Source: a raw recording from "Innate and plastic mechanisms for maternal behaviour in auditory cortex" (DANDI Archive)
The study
The authors image calcium in excitatory or inhibitory neurons of the auditory cortex of female mice while playing pure tones, recorded pup distress calls, or calls morphed faster or slower. They ask how much of the cortex's sensitivity to pup calls is innate, and how pup experience and oxytocin shape it.

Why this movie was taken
It is one recording of many, not chosen for what it shows and possibly uneventful. Mouse NV65 (C57BL/6) was a naive virgin co-housed with a mother and litter while slowed pup calls were played; she was imaged 24 h after first retrieving pups. Pure tones in half-octave steps were played during imaging; sound times are not stored. In vivo two-photon imaging of a calcium indicator (type not recorded) in excitatory neurons; a cell brightens as calcium rises with firing. One grey panel, 228 frames, 0 to 58.11 s, 3.9 frames per s, an excerpt of raw frames 315-548 of 1280. A 7-frame (1.8 s) running mean and 1.3 px smoothing blur brief events; fine flicker is photon noise. Fixed contrast, gamma 0.85, enlarged 1.5-fold. No motion or bleaching correction; scale not recorded; picture may be rotated or mirrored.

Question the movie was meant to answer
Do excitatory neurons in this field change in brightness while tones are played, and if so which, when and how strongly?

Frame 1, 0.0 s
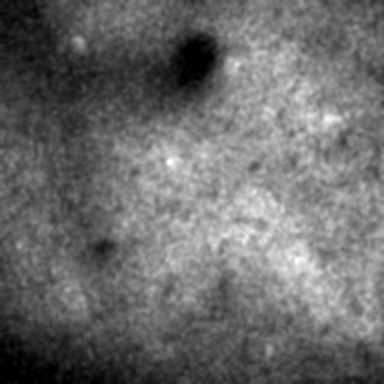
Excitatory neurons of the auditory cortex sit here in a dense mesh of their own dendrites and axons, all filled with a calcium indicator. Tones reach them through the auditory thalamus and local recurrent connections. When synaptic drive makes a neuron spike, voltage-gated channels admit calcium, the indicator brightens within a fraction of a second, and the signal decays as pumps and buffers clear the ion. From other work, each tone usually recruits only a sparse subset of these cells, because tuning and fast inhibition hold most of them silent. The recording asks which cells half-octave tones engage in a virgin female one day after she began retrieving pups; any effect of that experience needs comparison across animals.

At this moment the tissue looks mostly at rest: the neuropil gives a diffuse glow, and few somata stand out. The large, sharply dark oval is probably a blood vessel, which excludes indicator, with its shadow dimming neighbouring tissue; smaller dark spots may be capillaries or unlabelled cells. A few compact bright spots, one near the centre and one toward the vessel's far side, could be active cells, strongly expressing cells or processes. One frame measures brightness, not change, so it cannot say which are firing.

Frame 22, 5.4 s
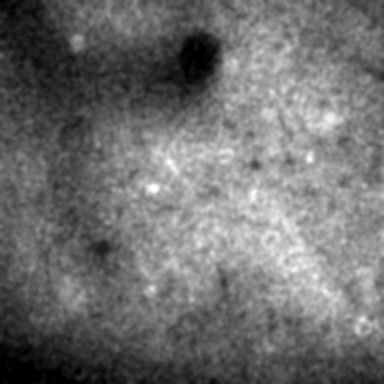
A few neurons or processes probably fire here, and the neuropil around them swells with them. A small structure at the field's edge rises by about 40%, is brightest near 1.5 s and is gone by 2.6 s; a cell in the bright band and a spot near the field's lower edge also start bright and fade to rest by about 3 s. Such rises and decays suit brief spike bursts, although the running mean stretches them and makes each begin up to 0.9 s early.

From about 4.6 s a second group becomes active: a compact spot flares just beside the central one, another sharpens beyond the small dark spots, and ring-shaped somata emerge in the bright band. The rings fit indicator filling cytoplasm but not nucleus. Over the same time the neuropil, with these structures left out, gains about 5% from its low at 3.1 s, so many axons and dendrites probably share the drive. The vessel's outline rounds slightly, so a small change of depth may help some cells appear. The central spot now looks like a short process, probably a dendrite. No response can be tied to a tone.

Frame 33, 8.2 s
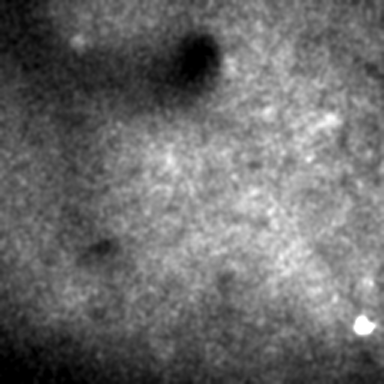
One neuron near the field's corner very probably fires a strong, sustained burst, carried on a rise shared by the whole neuropil. Its soma is a thin ring at 5.4 s, brightens sharply by 5.9 s and saturates the display by about 7.2 s, where it remains at 8.2 s, at least 75% above rest. A change of focus alone would hardly brighten one cell this much while landmarks nearby stay as they were. Continued spiking, or spikes arriving faster than pumps clear calcium, would hold the signal up. The ring's filling need not mean calcium entered the nucleus: clipping, blur or a plane grazing the cell's cap could hide the dark centre.

A smaller neighbour brightens at the same time, peaks near 7.2 s and is fading by 7.7 s, so the two may share a drive yet differ in how long they fire. The compact spot by the central process peaks near 6.4 s, at about 60% above rest, and has half faded by 7.7 s, as a calcium transient would. The neuropil peaks near 5.9 s, about 6% above its earlier low, and is back by about 8.2 s. In visual cortex such coherent neuropil modulation reflects many axons and dendrites together (PMC5519560). It may be tone-evoked or spontaneous; a small gain or depth change could add to it.

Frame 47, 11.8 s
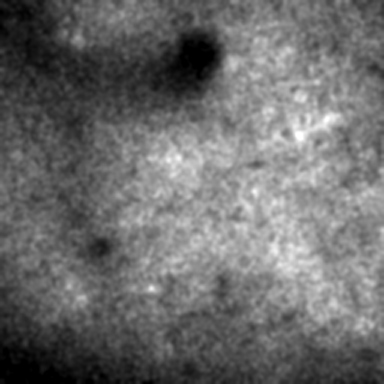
The corner neuron has stopped its strong firing and is clearing its calcium. It still saturates the display at 8.7 s, drops sharply by 9.5 s, looks like a faint ring by 10.5 s and is barely distinct at 11.8 s. It fades in place, as expected when pumps extrude or store calcium and the indicator releases it. Clipping hides the true peak, and the running mean blurs when firing ended.

As it fades, two structures across the field, probably somata, fire almost in step: one beside the small dark spot, another farther toward the field's edge. Both pass half-height at 9.2 s, peak near 10.5 s at about 60–70% above rest and are half faded by 11.3 s, so they probably receive a common drive. A third compact spot nearby peaks near 11.5 s. Below the vessel's far side a branching process also climbs from about 9.5 s and is brightest near 11.8 s, its two bright nodes joined by a thin arm; slow dendritic calcium entry fits this better than refocusing, because the tissue's fixed structure changes no more than noise.

The neuropil rises again by about 4% between 8.7 and 10.5 s, so this second group too fires on a shared swell.

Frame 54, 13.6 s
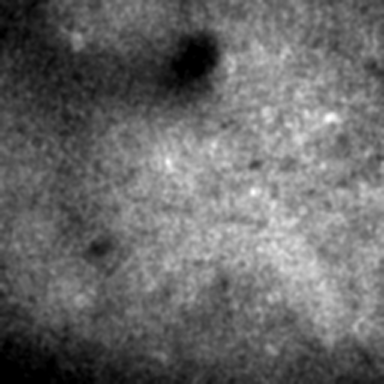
The field falls quiet as calcium from the previous group clears. The neuropil sinks by about 4% from its last peak, and the corner neuron, now back at baseline, no longer stands out. Below the vessel's far side, the branching process loses its nearer bright node between about 12.3 and 13.3 s, while the farther node stays bright and becomes compact. Calcium clearing from the nearer part of a dendrite explains this most simply, since that node had been climbing for several seconds before; a tilted process leaving focus remains possible, but the vessel's edge, the small dark spots and the bright cell across the vessel stay where they were to within the noise. The farther node's steady brightness suggests that it is partly a strongly labelled structure, whatever its calcium.

The third compact spot, near the small dark spot, is half faded by 12.8 s, consistent with a brief event. A different one in mid-field, weak at 12.3 s, brightens a little by 13.6 s; modest firing or noise could explain so small a change. Nothing indicates a population-wide response.

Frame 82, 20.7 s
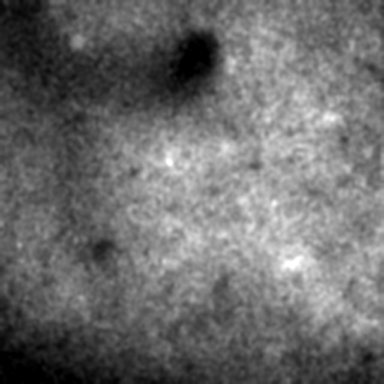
After several quiet seconds, a cell in the bright band between mid-field and the corner neuron probably begins to fire. No distinct bright body is visible there at 19.5 s, but by 20.7 s a compact, irregular one saturates part of the display, with a diffuse halo around it. A rise within about a second, to nearly 30% above rest, fits calcium entering during a spike burst in a soma or thick dendrite. Its decay will help test that.

The neuropil across the field rises with it, about 5% above the low it reached near 18 s, so the cell again fires on shared activity, perhaps many axons and dendrites receiving common input. The long quiet stretch from about 14 to 19 s has the opposite pairing: neuropil sinking, and no strong cell event.

Earlier, the mid-field spot is weaker at 14.8 s and gone by 15.9 s, so it was transient. The central process dims modestly from about 15.9 to 18.4 s, then returns in place, following the neuropil. Without sound times, none of this can be called tone-evoked.

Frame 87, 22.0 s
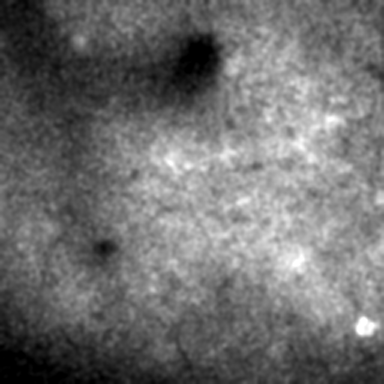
The neuron near the corner very probably fires a second strong burst, about fifteen seconds after the first began. Only a weak glow marks its place at 20.7–21.0 s; it is distinct by 21.2 s and saturates the display from about 21.5 to 22.0 s. Repeated, rapid calcium entry at the same place suggests a neuron recruited again by a similar input, or one prone to bursting; without sound times, tone preference cannot be tested.

The cell in the bright band rises about a second earlier and has begun to dim by 22.0 s, leaving a diffuse halo. That supports a spike burst. The staggered timing means that the two cells, if they share a drive, do not answer it at the same moment or for the same time.

The shared neuropil rise grows rather than fading, reaching about 8% above its earlier low by 21.5 s. It is strong below the vessel's far side, where the branching process re-emerges from about 21.5 s and a short streak between it and the central process brightens too. Many neurites there probably take up calcium together, although the tissue also slides slightly sideways, by far less than a cell's width.

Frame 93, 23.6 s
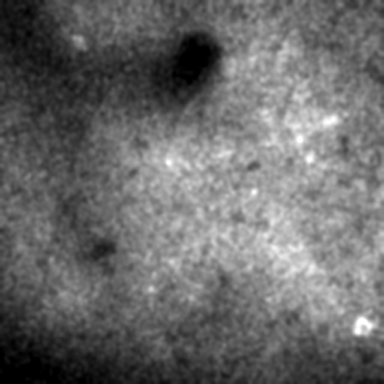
The corner neuron is passing its peak and starting to clear calcium from its second burst. Its soma saturates the display until about 23 s and is a bright ring with a slightly darker centre by 23.6 s. The ring suggests that cytoplasmic calcium remains high while the nucleus holds little indicator, so the filled look at peak was probably clipping or blur, although a plane now cutting deeper through the soma could also expose the centre.

The cell in the bright band finishes its decay: it is half faded by about 22.8 s, leaving diffuse glow, which strengthens the case for a spike burst. The shared neuropil rise ends too, falling by about 5% between 21.5 and 23.6 s, so the band cell and the neuropil return together while the corner neuron stays bright for longer.

Below the vessel's far side, the branching process resolves into compact nodes, and a tiny mid-field spot appears from 22.8 s. The nodes keep their brightness as the neuropil falls, so local calcium may persist there. The tissue also slides slightly sideways during these seconds, and its fixed structure matches the rest of the movie a little less well near 22.3 s, so some of the sharpening may be movement.

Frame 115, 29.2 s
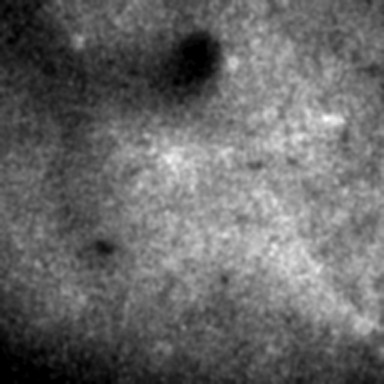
The corner neuron very probably fires a third burst, only about four to five seconds after its second. Its soma clears much of its calcium by 25.3 s, nearly saturates the display at 26.4 s, peaks near 27.4 s and is weak again by 29.2 s. This unequal spacing fits recruitment by varying input, such as different tones, or spontaneous bursting; without sound times these cannot be separated.

The cell in the bright band brightens again by 26.4 s, is still near its peak at 27.1 s and has half faded by 27.6 s. A compact structure near the field's lower edge, weakly bright in the opening seconds, climbs with them to almost 60% above rest at 27.1 s and then dims. All three start within about half a second of each other, which suggests shared drive, and the band cell again fades a little before the corner neuron.

The neuropil rises by about 5% between 25.1 and 26.9 s and sinks again by 28.9 s, in step with these cells. The branching process's nearer node fades by 25.3 s, then brightens again with the group to about 27.6 s before declining, so it probably joins the same activity. A faint ring beside the vessel by 29.2 s may reflect focus or noise.

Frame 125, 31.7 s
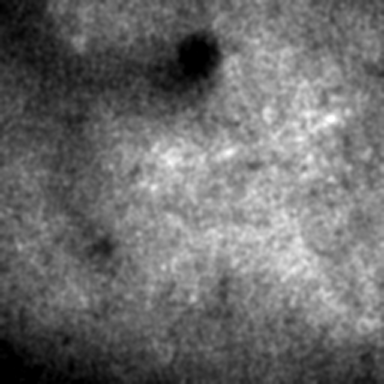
The field first returns to rest, then begins another shared rise. The corner neuron, after its third burst, settles into a thin, faint ring by about 29.7 s and stays there, as expected once pumps have brought cytoplasmic calcium back near baseline. The cell in the bright band shows no distinct body, so neither cell bursts again here.

From about 30.2 s a different set becomes active. The compact spot beside the central process, which flared in the first seconds, brightens again to about 25% above rest. A short oblique streak sharpens between the central process and the branching process by 31.7 s; it lies at a separate place from the central process, which hardly changes. The branching process's farther node also brightens and grows an oblique tail toward the nearer one. The neuropil rises by nearly 5% between 28.9 and 31.7 s, so these rises probably report neurites taking up calcium together.

The vessel's outline rounds and its centre shifts slightly over the same seconds, so a small change of depth may help redraw the thin processes. The small dark spots and the bright cell across the vessel stay within noise, which argues against a large one.

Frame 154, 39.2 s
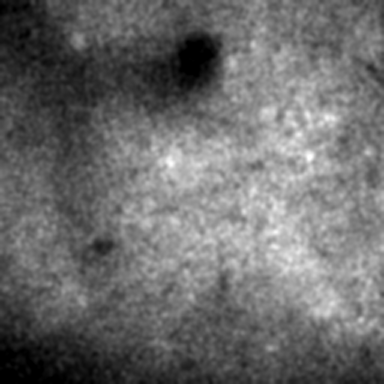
The branching process below the vessel's far side very probably takes up calcium here, the strongest event of the interval. Its nearer part rises from about 32 s, saturates the display as a forked body at 33.0–33.5 s, dims markedly by 34.3 s and is back near rest by about 36 s. The arm to the farther node brightens first, peaking near 32.3 s, and fades while the fork is still at its height, so the two ends are probably one process whose thinner part clears sooner. A small structure just beyond the fork, about 30% above rest at 33.3 s, follows the same course and may belong to it. Dendritic input or back-propagating spikes could each do this. A rounded cell near the field's lower edge rises about 40% and fades over the same seconds.

The neuropil peaks near 32.3 s, about 5% above its earlier low, and again slightly near 37.4 s. With the second rise a separate compact spot below the fork becomes distinct by 36.6 s, peaks near 38 s and is partly faded at 39.2 s. The short streak fades by about 33.3 s, while the central process stays visible. The corner neuron brightens only slightly around 35.8 s, with no burst comparable to its earlier ones.

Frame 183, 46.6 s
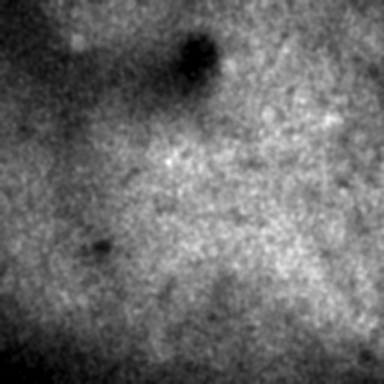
A neuron or thick dendrite not picked out before, between the bright band and the field's edge, very probably fires a brief burst. Its compact, roughly triangular body is indistinct at 44.0 s, climbs to about 70% above rest and nearly saturates the display by 45.3–45.6 s, and is mostly faded by 46.6 s. The outline would suit a pyramidal soma or dendritic branch point. Rapid calcium entry and clearance explain this best, because neighbouring landmarks do not change with it. The neuropil rises by nearly 5% between 43.0 and 44.8 s as it starts.

Earlier, the corner neuron has a weaker event: its ring brightens from 40.4 to 41.7 s and fades by 43.0 s, consistent with fewer spikes than in its earlier bursts. A second ringed soma, below mid-field, rises by about 35% and falls over the same two seconds, so the two probably share a drive; they are far apart, and no general sharpening accompanies them. Both stay as rings, with a darker nucleus, because neither reaches the display's limit.

The compact spot below the fork stays bright until about 41.7 s and is back near rest by 45.3 s, so the dimming noted at 39.2 s was not its final decay. Prolonged local calcium or repeated small events could explain this.

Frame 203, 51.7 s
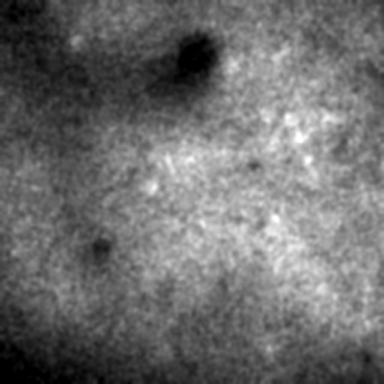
The cortex stays mostly quiet until about 50 s, with the neuropil at one of its lowest levels. Several small processes then become active together as the neuropil rises by about 6% between 49.9 and 51.7 s. The nearer part of the branching process begins to brighten by 50.9 s and resolves into compact nodes by 51.7 s, and the small structure beyond it rises with it, as both did near 33 s. The farther node does not join: it is slightly dimmer than at 49.7 s.

Two compact spots, one beside the central process and one in mid-field, emerge mainly between 50.9 and 51.7 s. The first is at the same place as the spot that flared near 6 and 31 s, so it is probably a small cell or dendrite recruited repeatedly. The central process sharpens into a short line, separate from the streak seen near 31.7 s. The fixed structure of the tissue matches the rest of the movie less well around now, so a small movement probably contributes as well; shared firing and a startle-like shift of the brain could come together.

A weak spot near the field's lower edge is clearest around 49.2–50.9 s and then dims, possibly a small event. The triangular body does not reappear and the corner neuron does not burst.

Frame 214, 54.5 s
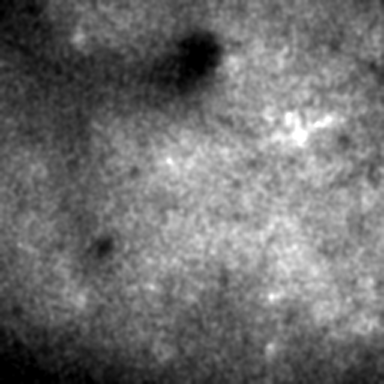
The forked part of the branching process very probably takes up calcium strongly again, about 21 s after its event at 33.0 s. Its nodes dim by 52.7 s, then brighten from 53.2 s until a connected, forked body saturates the display at 54.0–54.5 s. The farther node dims with the nearer ones and then rises with them, along a bright arm that joins it to the fork by 54.0 s, so they are probably parts of one dendritic tree. Spikes or strong dendritic input opening calcium channels over the whole visible fork would explain that.

The spot beside the central process and the mid-field spot fade, the first by about 53.2 s and the second more slowly. The fixed structure of the tissue matches the rest of the movie least well at about 52–53 s, so a small movement probably hastens their loss, but the first rose and fell at the same place and speed in its earlier events, which fits calcium clearing. A compact spot below mid-field rises from 53.2 s to about 40% above rest and persists, and the soma toward the field's edge that fired near 10 s begins to brighten weakly. The neuropil gains about 3% between 52.7 and 54.5 s.

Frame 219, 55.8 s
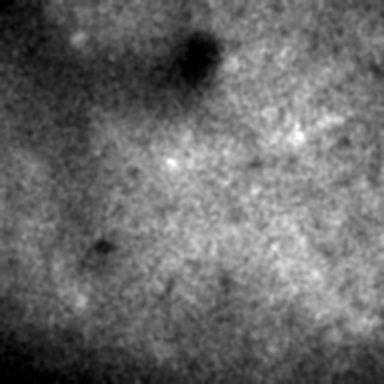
The forked process is clearing its calcium after its second strong event, which supports real activity there rather than refocusing alone. Its node stays saturated until about 55.3 s and shrinks to a small bright core by 55.8 s. The short prong and the arm toward mid-field fade from about 55.0 s, and the longer arm toward the field's edge dims over the same second but remains visible. Thin dendrites generally clear calcium faster than thick ones because they have more membrane per volume, so this order, branches before node, would suit a branch point with fine branches. Clipping, however, hides the node's early decay.

The other members of the group fade too: the compact spot below mid-field is half gone by about 55.3 s and one near the lower edge dims to rest by 55.8 s, while the soma toward the field's edge holds a weak rise, roughly 20% above rest. The neuropil falls by about 3% from 54.5 s. A decline shared by cells, branches and neuropil fits the end of one episode of common drive. The central process brightens modestly against that trend, so a slight change of focus may also be present, but the tissue's fixed structure gives no sign of a large one.

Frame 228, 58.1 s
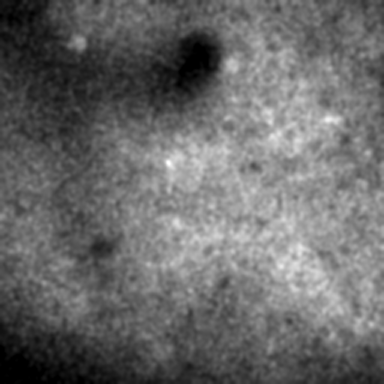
The forked process finishes clearing its calcium: its bright core is weak by 56.6 s and has no distinct body by 57.3 s. This second strong rise and decay, like the one at 33.0 s, fits a spike burst or strong dendritic input. The end of its longer arm remains as a compact spot, the farther node, which is visible through most of the movie and so probably is partly a well-labelled structure with a high resting brightness.

The neuropil sinks to about 5% below its 54.5 s peak by 57.1 s and begins to recover in the last second, without a new cell event before the excerpt ends. A faint, thin, curved dark line, probably a capillary, emerges below the vessel's shadow from about 57.6 s, so a slight change of depth is possible; the vessel and the small dark spot stay in place. The central process persists as a sharp point, so its brightness alone does not show firing.

The corner neuron ends at rest. A few structures were active repeatedly, in small groups that tended to fire as the whole neuropil rose. That argues for common drive, but without sound times neither the groups nor the neuropil rises can be called tone-responsive.

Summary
Excitatory neurons of the auditory cortex receive sound through the thalamus and local recurrent connections. Spiking admits calcium, which brightens the indicator until pumps and buffers clear it. Here a few structures fired in small groups, riding on neuropil rises of about 3–8% shared across the field. A neuron near the field's corner very probably burst three times: it rose at 5.9 s and saturated at about 7.2–8.7 s, again at 21.5–23 s, and nearly saturated at 26.4–27.4 s. It was a thin ring between bursts and had a weaker event near 41.7 s, together with a second ringed soma. Two somata across the field fired in step near 10 s. A cell in the bright band fired near 21 and 26.4 s, a spot near the lower edge at 27.1 s, and a triangular body at 45.6 s. A spot beside the central process fired near 6, 31 and 52 s. A forked process below the vessel's far side rose strongly near 33.3 and 54.5 s, and more weakly near 12, 22, 27 and 52 s. Movement was small, clearest near 1–2, 22–24 and 52–54 s.

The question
Partly answered. Several structures very probably changed in calcium. The corner neuron is the strongest case (up to 60–75% above rest, clipped at its first two peaks), then the triangular body (about 70%), the two somata near 10 s (60–70%), the spot beside the central process (60, 25 and 43%), the spot near the lower edge (57%) and the band cell (almost 30%, partly clipped). The forked process also clipped, so its strength is a lower bound. Rises took about a second and decays one to a few seconds, both stretched by averaging. The main groups of events coincided with neuropil rises far more closely than chance would give (about 0.3% of shifted timings did as well). Several neuropil rises came about 5 s apart, but that regularity was no better than chance. Without sound times the movie cannot say whether tones caused any event. In another recording of the same field, with pup calls playing, the corner neuron also fired, so it need not be tone-specific. One animal cannot show an effect of pup experience.

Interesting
1. Cells fired mostly when the neuropil rose. Each rise may be a volley of thalamic and recurrent input, evoked by a sound or by spontaneous changes of state; coherent neuropil fluctuations independent of stimuli are known in visual cortex (PMC5519560). The coincidence is well supported; its cause is a guess, and a small gain or depth change could add to the glow. Tone times, silent trials and a calcium-independent reference label would decide.

2. The band cell fired about a second before the corner neuron near 21 s and with it near 26 s, fading sooner both times. They might share input but differ in inhibition or adaptation. Timing is moderately certain; coupling is a guess. Cross-correlating motion-corrected traces over all 1280 frames would test it.

3. The fork and its farther node brightened along a joining arm at about 12, 32 and 54 s, but near 52 s the nearer nodes brightened while the farther one did not. This could be dendrite-wide calcium at some times and branch-specific calcium at others, or a second structure overlapping the arm's end; slight movement near 52 s weakens the contrast. A depth stack tracing the fork to its soma, with fast imaging of both, would decide.

